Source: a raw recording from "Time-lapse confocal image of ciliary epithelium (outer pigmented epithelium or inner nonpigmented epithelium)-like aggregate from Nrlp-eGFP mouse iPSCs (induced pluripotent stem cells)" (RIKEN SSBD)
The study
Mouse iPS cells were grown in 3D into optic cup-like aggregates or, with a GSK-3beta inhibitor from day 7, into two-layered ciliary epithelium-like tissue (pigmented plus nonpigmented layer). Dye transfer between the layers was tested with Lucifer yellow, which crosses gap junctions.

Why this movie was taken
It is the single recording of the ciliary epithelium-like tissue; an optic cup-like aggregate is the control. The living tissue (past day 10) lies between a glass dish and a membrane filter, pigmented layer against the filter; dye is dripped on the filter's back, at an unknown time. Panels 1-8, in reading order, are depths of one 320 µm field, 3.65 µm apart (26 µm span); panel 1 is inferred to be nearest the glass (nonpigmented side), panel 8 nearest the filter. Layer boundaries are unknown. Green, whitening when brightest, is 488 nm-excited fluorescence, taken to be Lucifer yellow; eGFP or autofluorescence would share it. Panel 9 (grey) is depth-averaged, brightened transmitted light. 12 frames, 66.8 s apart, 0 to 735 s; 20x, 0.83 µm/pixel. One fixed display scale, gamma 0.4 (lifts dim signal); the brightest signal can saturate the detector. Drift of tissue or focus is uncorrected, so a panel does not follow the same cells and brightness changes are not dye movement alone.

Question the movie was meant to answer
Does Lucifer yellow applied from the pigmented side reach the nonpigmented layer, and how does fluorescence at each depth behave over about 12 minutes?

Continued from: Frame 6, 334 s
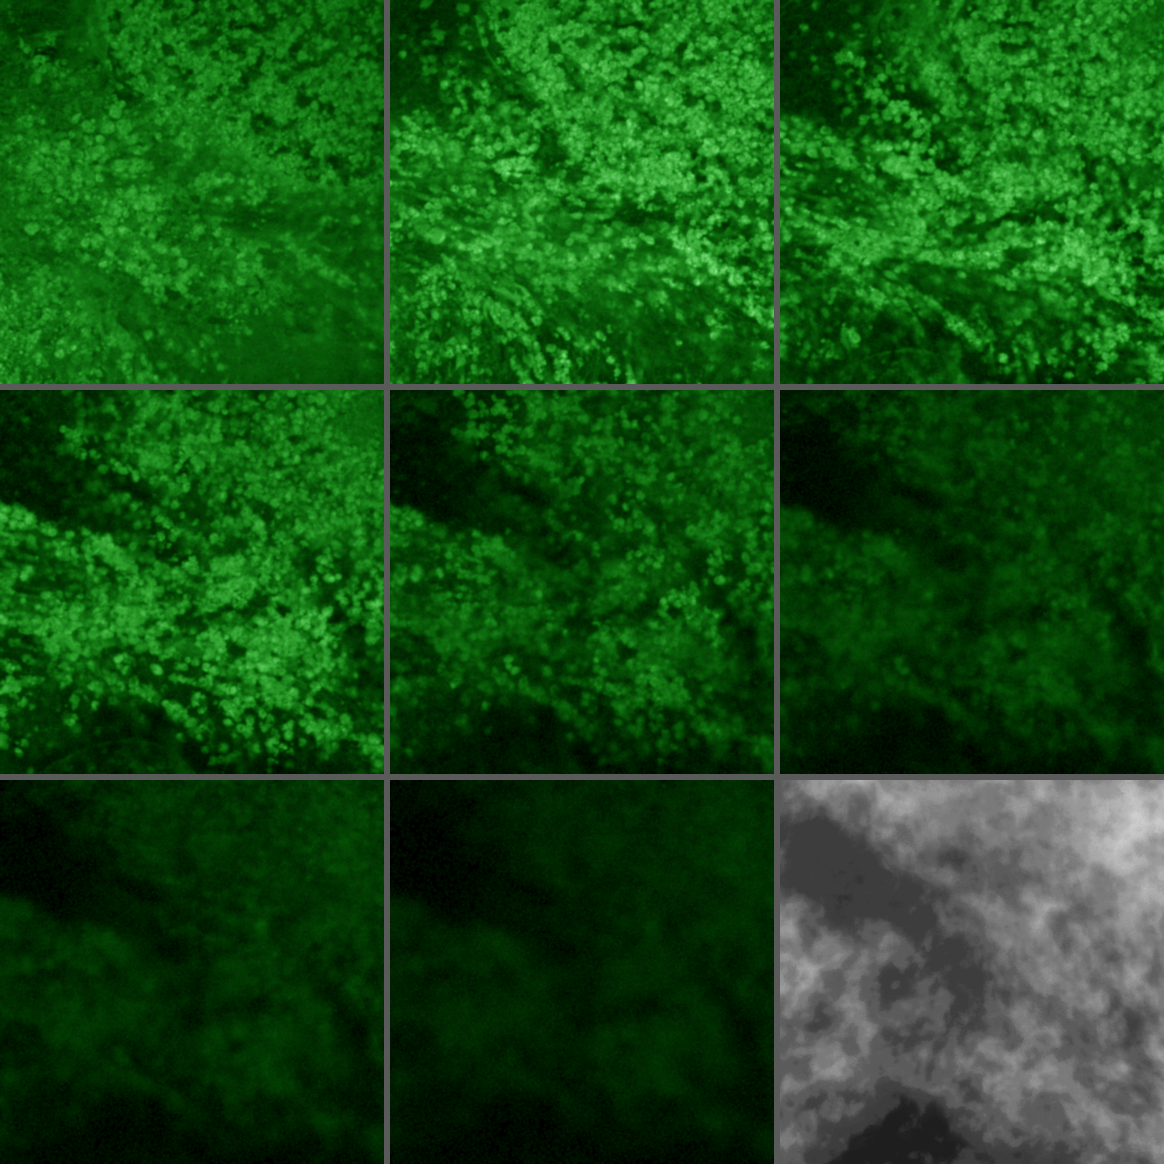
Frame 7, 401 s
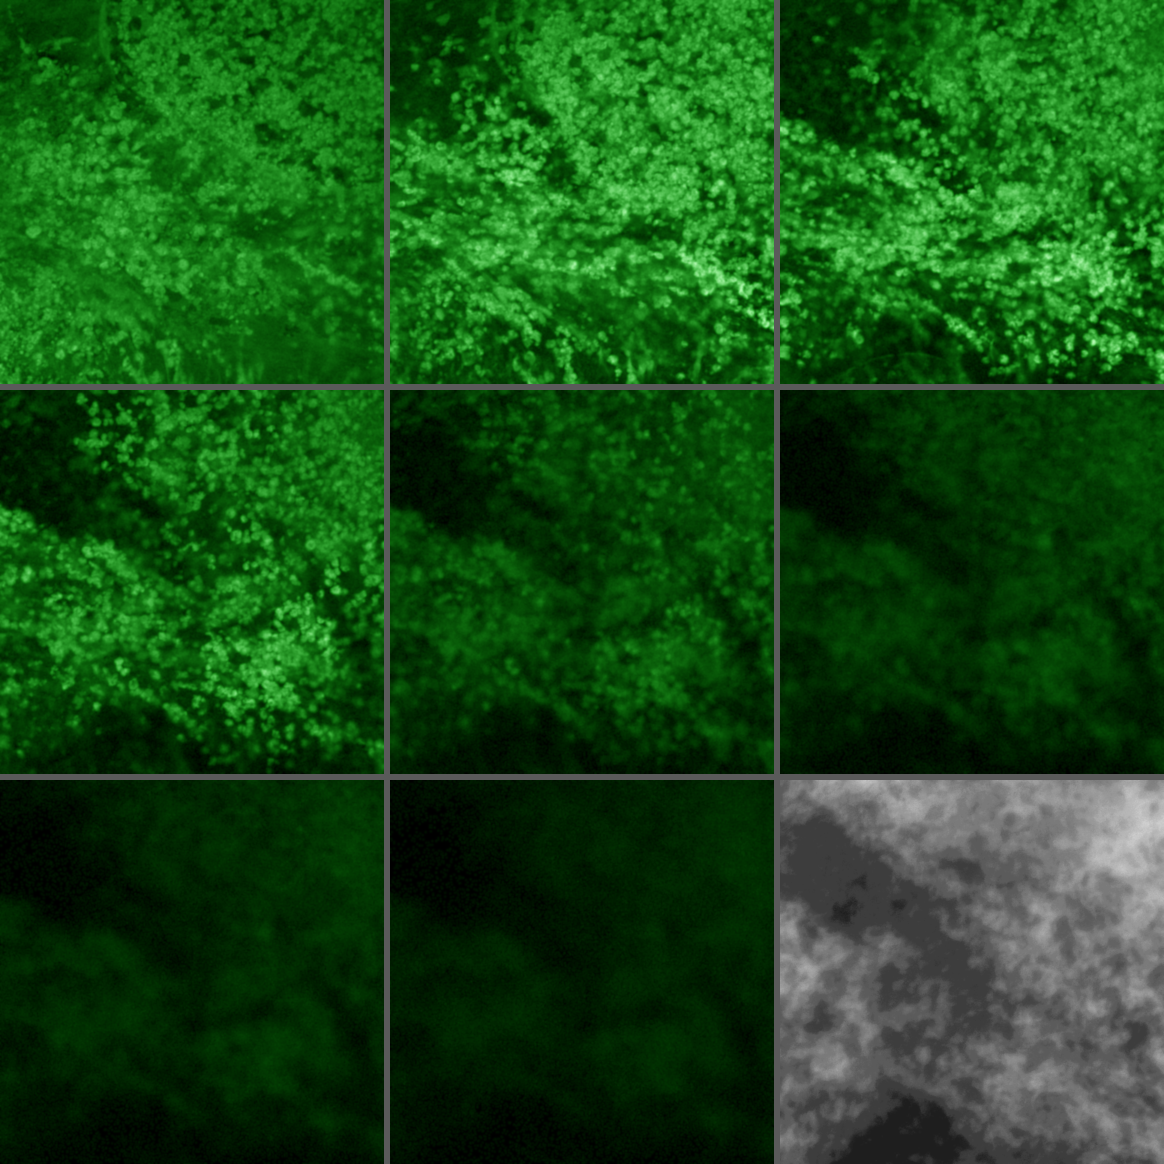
The tissue is moving on two axes at once. Along depth, cells from about one plane nearer the filter now appear in panels 3-5, either because tissue moves toward the glass or because focus drifts toward the filter. Sideways, the part of the sheet away from the light-blocking margin slides back by some 10-15 µm, opposite to its previous movement, while cells beside that margin stay within a few micrometres. A strained sheet partly rebounding, or a filter settling, would do this. The light-blocking area at the margin barely enlarges, so no more pigment-dense tissue is being drawn in.

Panel 4 now carries what lay in panel 5, including its bright cluster and scattered cells, while panel 3 carries cells from panel 4. Panels 5-6 lose sharp cell outlines as well as brightness.

Some dye filling may continue: panels 1-3 brighten by 13-18%, and panel 3 now outshines both earlier planes 3 and 4. A shift alone should not do that, although sharper focus or less light loss nearer the glass could contribute. The deep dimming again says little about dye leaving pigmented cells, and gap-junctional passage remains undistinguished from leakage.

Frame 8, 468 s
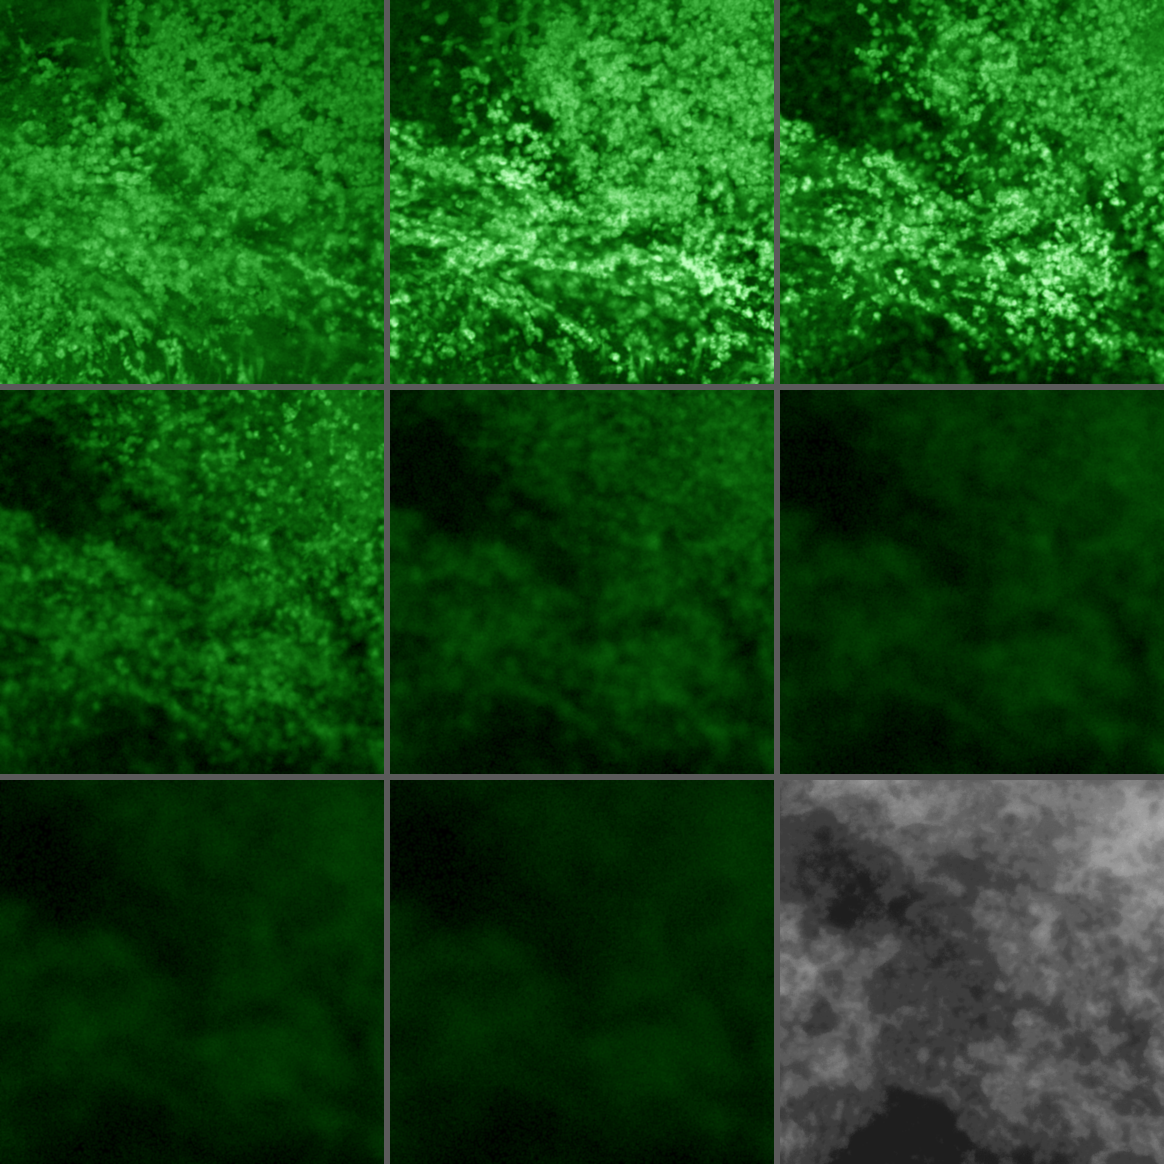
Cells from nearer the filter are still moving into shallower planes, by about one plane (roughly 3.65 µm) through the middle depths. Panel 3 now holds the bright cell cluster that lay in panel 4, panel 4 resembles the earlier panel 5, and panel 2 gains the oblique row of cells previously in panel 3. Panel 1 keeps much of its pattern, so it has shifted less. Uniform focus drift should move every plane equally, so the tissue is perhaps being squeezed toward the glass, although drift may contribute. Sideways movement has nearly stopped.

The cluster is brighter in panel 3 than it was in panel 4. A shift alone should carry brightness along with the cells, so these cells are probably still accumulating Lucifer yellow; tighter packing, sharper focus or less light lost nearer the glass could also contribute.

Transmitted light falls by 17-20% over the whole field with its pattern kept. Local folding cannot do that; a change in the light path is likelier, perhaps fluid added or moved above the filter. The deepest planes, scanned last, stop dimming: panel 7 holds level and panel 8 gains about a third, as blurred haze, which could be out-of-focus light or new dye near the filter. Filling of discrete cell bodies fits gap-junctional supply, but uptake of leaked dye would look the same.

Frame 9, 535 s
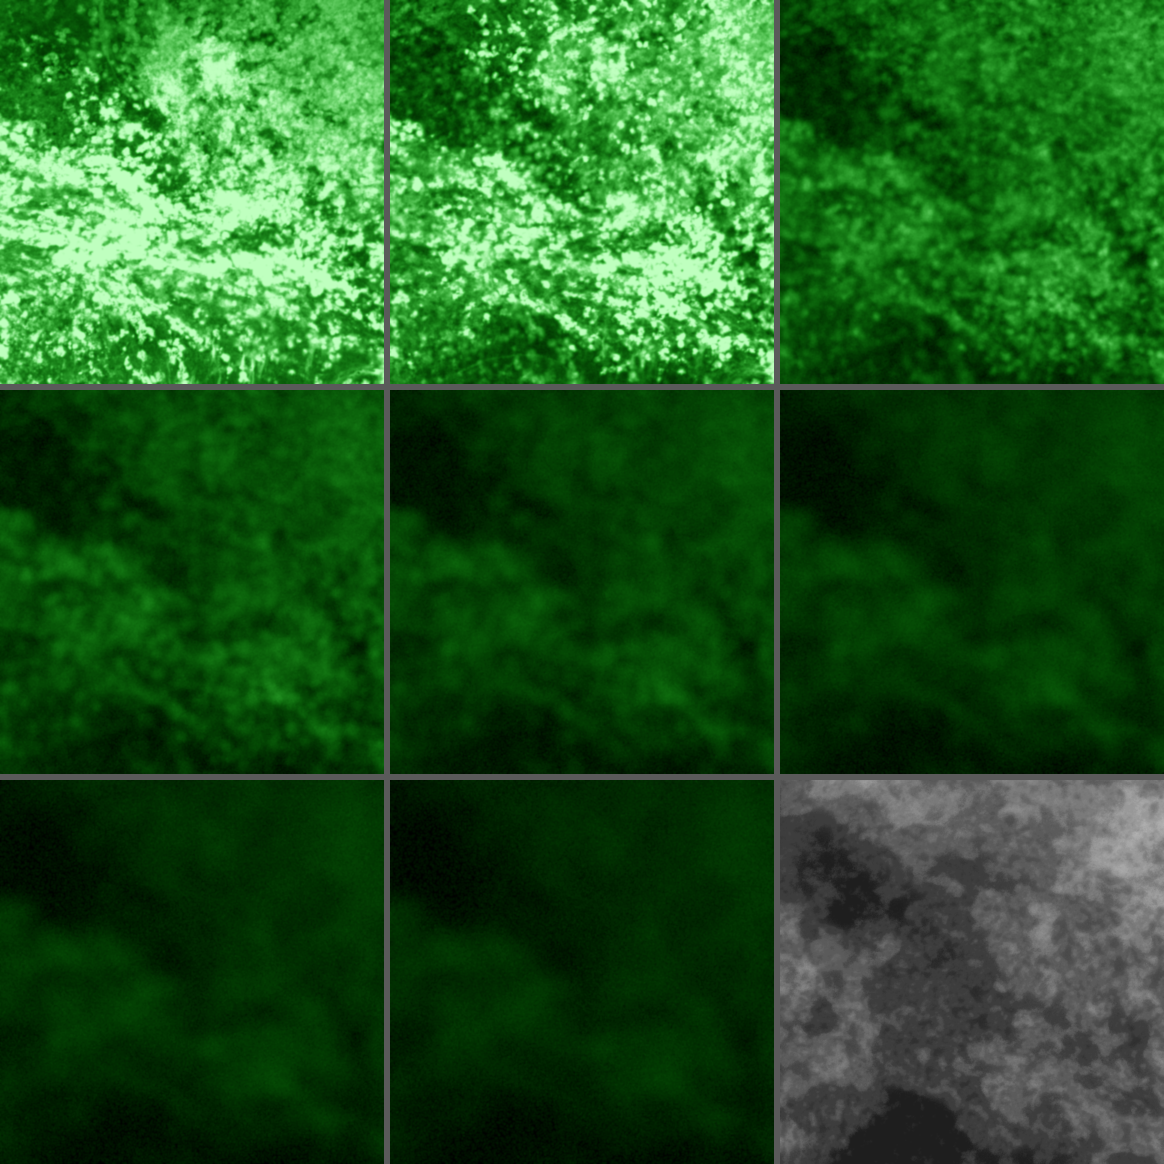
Fluorescence abruptly doubles through the imaged depth, probably because a new supply of Lucifer yellow has arrived, while the tissue has moved about one more plane toward the glass or focus has drifted toward the filter. Panel 1 now carries panel 2's rows and panel 2 carries panel 3's cluster, and each plane is about 2.0-2.4 times as bright as the plane it replaced. Panels 5-8 also gain, by 12-48%, though as blurred haze that may be glare from bright cells nearer the glass, where many now saturate. Movement alone cannot explain this.

So even a rise could come from the instrument. Unchanged transmitted light argues against a stronger laser, if the same beam forms both images, and the grain at a given brightness has not coarsened, as higher detector gain should make it. Dye is the better reading.

Transmitted light is almost unchanged, so folding has paused. Because panel 1 now shifts too, focus drift looks more likely than the squeezing I favoured.

Such a sudden rise suggests a breach, dye reaching the glass side, or more dye above the filter. Between porcine pigmented and nonpigmented cells, gap-junctional dye transfer was followed over many minutes (PMC10051954). Spaces between cells brighten as well, consistent with leakage or out-of-focus light, and damaged membranes could admit dye as readily as gap junctions.

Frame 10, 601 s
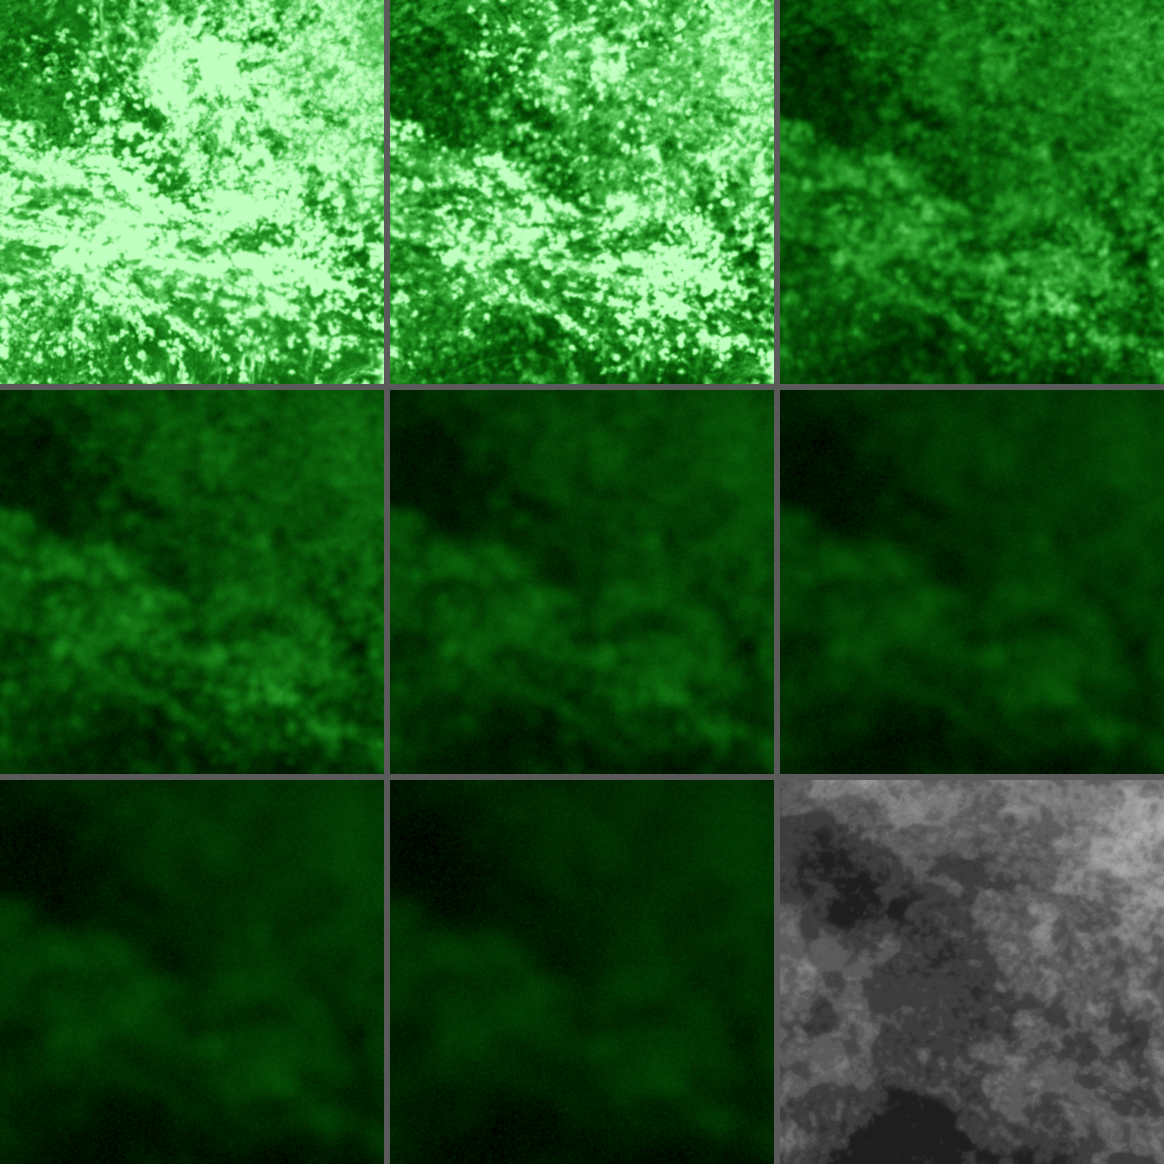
The surge in fluorescence finishes, and movement no longer confuses the reading: cell positions match between the two times and transmitted light barely changes. Panel 1 rises most, but very unevenly. Its unsaturated cells and the gaps between them nearly double in the part scanned first at 535 s, and gain only 15-20% in the remainder. The matching part of panel 2, scanned some 8 s later, gains little. The simplest reading is that the previous frame caught the surge in progress, and that it levelled off within several seconds, rather than that cells nearest the glass went on filling for another minute. A region of late-filling cells confined to panel 1 would look similar.

Panels 2-8 rise by about 6-12%, so Lucifer yellow supply is still slightly ahead of loss at all depths, or more out-of-focus light reaches the deep planes. The blurred light beneath panel 1's saturated band rises by up to 20%, which hints that those brightest cells are still gaining although saturation hides it.

A rise over so much of the sheet within seconds suits dye spreading through connected spaces or a change in the supply better than slow passage from cell to cell. It does not settle how dye entered the cells.

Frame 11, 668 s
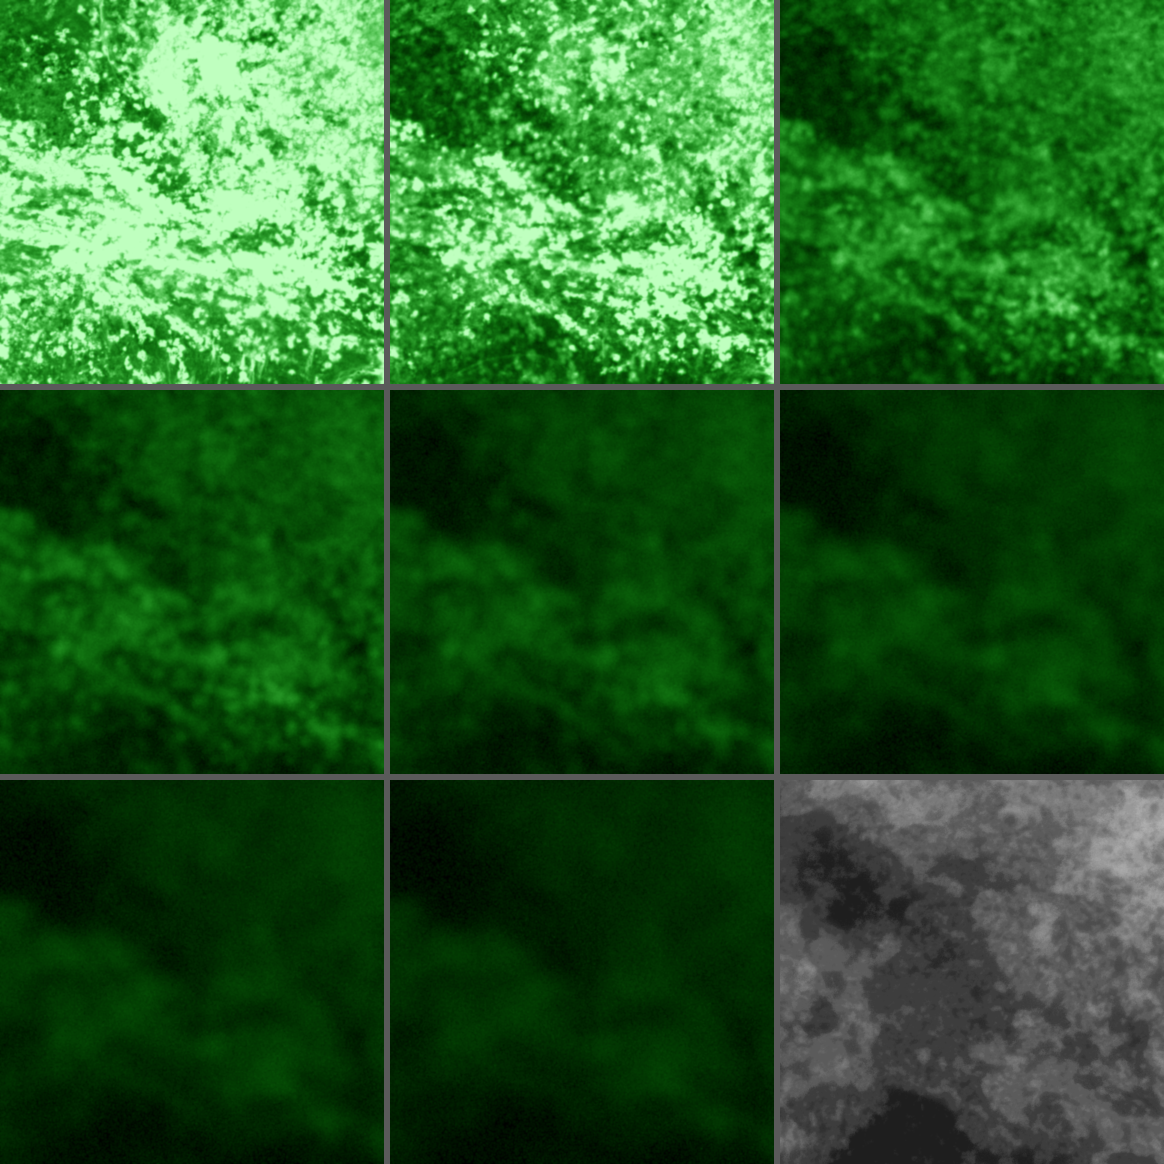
Cells on the presumed nonpigmented side hold their fluorescence and gain only slightly, so the late burst has all but stalled. The same cell bodies and dark gaps persist in panels 1-2. Unsaturated cells and gaps in panel 1 rise by about 5%, panels 2-3 are level, and panels 4-8 rise by 1-2% at most. Saturation could hide a further rise in panel 1's brightest cells, but the dimmer cells beside them show that little more is arriving. Lucifer yellow entry and loss have probably come close to balance, or the supply has run low.

The tissue is also still, and the signal survives another scan, so bleaching is slow unless fresh dye replaces it. That weakens bleaching as a cause of the earlier deep dimming.

The steep fall in brightness with depth also persists. Free dye in connected spaces should even out over 26 µm within seconds to tens of seconds, so most is probably held in cells, or light loss dims the deeper planes. Retention does not reveal how the dye entered, whether through gap junctions or after leakage.

